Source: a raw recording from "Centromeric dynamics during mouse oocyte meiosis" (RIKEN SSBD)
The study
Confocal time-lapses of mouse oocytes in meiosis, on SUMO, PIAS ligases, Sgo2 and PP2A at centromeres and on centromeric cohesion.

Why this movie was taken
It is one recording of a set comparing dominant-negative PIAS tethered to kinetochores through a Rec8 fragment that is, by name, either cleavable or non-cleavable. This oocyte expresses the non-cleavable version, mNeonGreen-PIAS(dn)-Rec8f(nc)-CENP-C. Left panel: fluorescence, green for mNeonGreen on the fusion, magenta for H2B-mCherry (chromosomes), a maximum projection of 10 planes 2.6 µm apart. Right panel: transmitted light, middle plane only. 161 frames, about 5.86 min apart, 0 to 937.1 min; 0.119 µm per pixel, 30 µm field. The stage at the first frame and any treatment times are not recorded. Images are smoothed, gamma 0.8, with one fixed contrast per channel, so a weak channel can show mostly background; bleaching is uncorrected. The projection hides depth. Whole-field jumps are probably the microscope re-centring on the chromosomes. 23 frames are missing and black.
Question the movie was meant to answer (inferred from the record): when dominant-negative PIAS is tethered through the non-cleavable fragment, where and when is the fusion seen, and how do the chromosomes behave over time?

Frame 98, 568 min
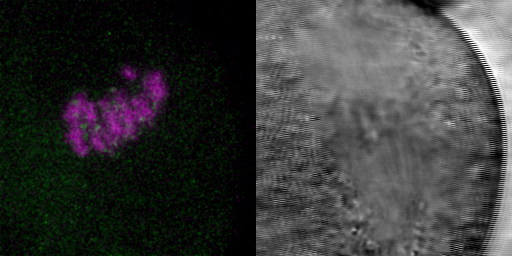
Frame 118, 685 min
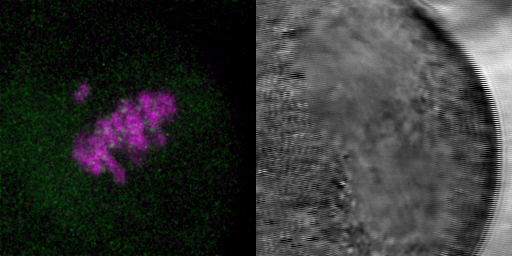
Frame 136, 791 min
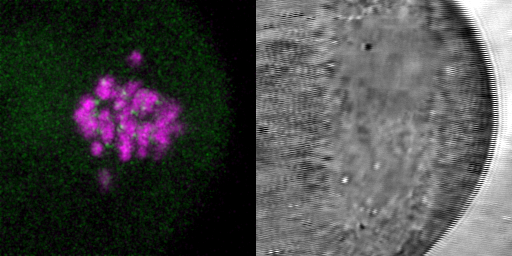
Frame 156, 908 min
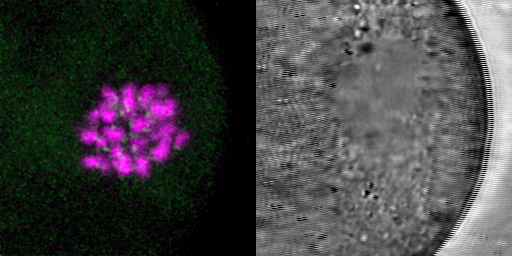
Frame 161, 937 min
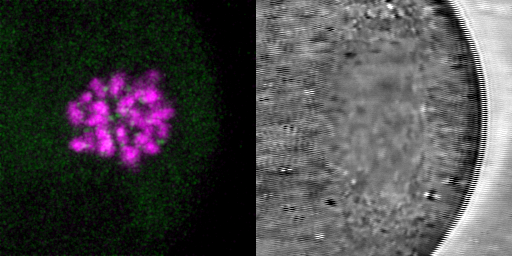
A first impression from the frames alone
Small chromosome units with about half a dyad's H2B repeatedly leave the metaphase II-like group. Frames show: faint, compact units stand off the group at 568, 685, 691, 750, 791 and 879 min; earlier notes add 703, 738-744 and 820 min. Noted measurements put most at about 1-3.5% of the set's H2B, where an average dyad of 20 should hold 5%. Established knowledge: sisters should stay joined at centromeres until anaphase II, because Sgo2-PP2A protects centromeric Rec8. Inference: some sisters may have separated early, as expected if blocking SUMO ligation at centromeres weakens protection. The smallest dyads, or units partly outside the z-stack, could look as faint. Cleavable-linker oocytes also shed small units, so a linker effect is not shown.

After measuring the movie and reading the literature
Small chromosome units leave the second-meiosis plate
In a mouse egg carrying a SUMO-blocking protein at its centromeres, small chromosome pieces with well under the expected DNA-label signal repeatedly leave and rejoin the lined-up chromosomes in the second meiotic division, which suggests, without proving it, that a few sister chromatids came apart too early.

Three tests that would settle this could not be run: counting centromeres on each unit (green is near background), measuring H2B in 3D, and comparing with an oocyte lacking the construct. What follows is therefore a size argument.

In metaphase II a mouse oocyte should hold 20 chromosomes, each of two sisters joined at the centromere. In this oocyte, which carries dominant-negative PIAS at its kinetochores, small compact H2B units leave the plate and return between about 568 and 879 min: 19 of 59 usable frames, in 6 episodes. That part of the first reader's note is right.

Whether they are half chromosomes is harder. A maximum projection hides overlapping chromosomes in the group, so the simple 5% benchmark is unsafe. I used isolated bivalents of the same oocyte in meiosis I as a ruler. They read 7.3% of the set (minimum 3.4), while the MII units read 2.7%, a ratio of 0.37 that stays at 0.37-0.40 over three thresholds; 23 of 25 unit-frames lie below the level expected of the smallest dyad. In 5 frames two small units stand on opposite sides of the plate. Only one mouse dyad is that small (established knowledge), so two at once suggest single chromatids.

Several measurements go the other way. Detached units occur in all six oocytes, but the half-size result is stable in only three (main, L50, L22). L1 reverses at one threshold, and L21 and L47 give 0.48-0.63, which small dyads could explain. What is probably one unit varies from 1.6 to 2.8%, pair members are unequal at frames 135-136, and a model of the 2.6 µm z-steps shows that signal could fall by half or more in some frames. The projection could thus produce part of the faintness, though not the detachment itself. Late plates show no excess of objects.

I put early-separated chromatids at about 60% for this movie. The cause is untested: both linkers show detached units, so no linker effect is shown, and nothing here separates PIAS inhibition from handling or overexpression.

The behaviour is known. Single chromatids in mouse metaphase II oscillate between the poles or sit in the plate (PMC11442388), and chromatids freed by partial REC8 loss scatter and often realign (PMC9858517). What is left is the PIAS setting, and the source paper, which I could not read, may well report it. A metaphase II spread with a centromere marker, including uninjected oocytes, would decide.

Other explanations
1. Misaligned small intact dyads, one of them perhaps recurring: about 22%. For: single-unit frames, L21 and L47 ratios of 0.48-0.63, and watershed pieces of 2-3% inside plates. Against: two small units at once in 5 frames; 92% below the chromosome 19 level.

2. Ordinary dyads dimmed between planes or at the stack edge: about 15%. For: the z-model allows it; the same unit varies 1.6-2.8%; blurred units at 135-136. Against: meiosis I bivalents under the same sampling are never below 3.4% in the main movie (larger objects, so an imperfect control); units are also small in area (215 vs 678 px).

3. Fragments or polar-body debris: about 3% here, more in L22 and L50.

4. On cause, whichever identity holds: generic early separation or misalignment from culture, light or overexpression rather than PIAS(dn). Not excluded; I give it about 40%, without a control.

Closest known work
PMC11442388 (opened; nearest): live H2B-mCherry/CENP-C imaging of mouse oocytes with single chromatids (Sycp3-/-). At metaphase II single chromatids 'either oscillated between the poles or remained stable within the metaphase plate'. Same: the behaviour. Differs: chromatids identified by a centromere marker; Sycp3 loss, not SUMO inhibition. Left as new: only the setting, with PIAS(dn) at centromeres, and there the identity is unproven.

PMC9858517 (opened): partial REC8 degradation in MII eggs scatters single chromatids; about 62% of misaligned ones return to the equator. Differs: direct REC8 loss, 3D volumes.

PMC5612927 (opened): Mps1 inhibition or Sgo2 loss gives early sister separation. Differs in the protein blocked.

PMC8629431 (opened): centromeric REC8 cleavage and loss of pericentromeric cohesion; no SUMO.

PMC7617652 (opened): reduced SGO2 bridge in human oocytes; single chromatids after MPS1 inhibition.

PMC11496499 (opened): Aurora-B SUMO-site mutants disturb spindle and alignment, a route to misalignment without cohesion loss.

PMC5454377 (abstract only): early sister separation in MII with maternal age.

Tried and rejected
Green foci per unit: near background, and the random-disc null overlaps the units; not diagnostic. Counting plate objects for an excess over 20: watershed merges and splits; 17-19 in the main movie, undecided. Frames 92-95 as dyad reference: blurred and cut by the border. Cleavable versus non-cleavable frequency: n=2 and 4, wide spread, polar bodies intrude; no claim. My earlier statement that the half-size result holds in 6 of 6 oocytes was withdrawn after the threshold test: robust in 3 of 6. My earlier count of 6 frames with two units was reduced to 5 with two small units.

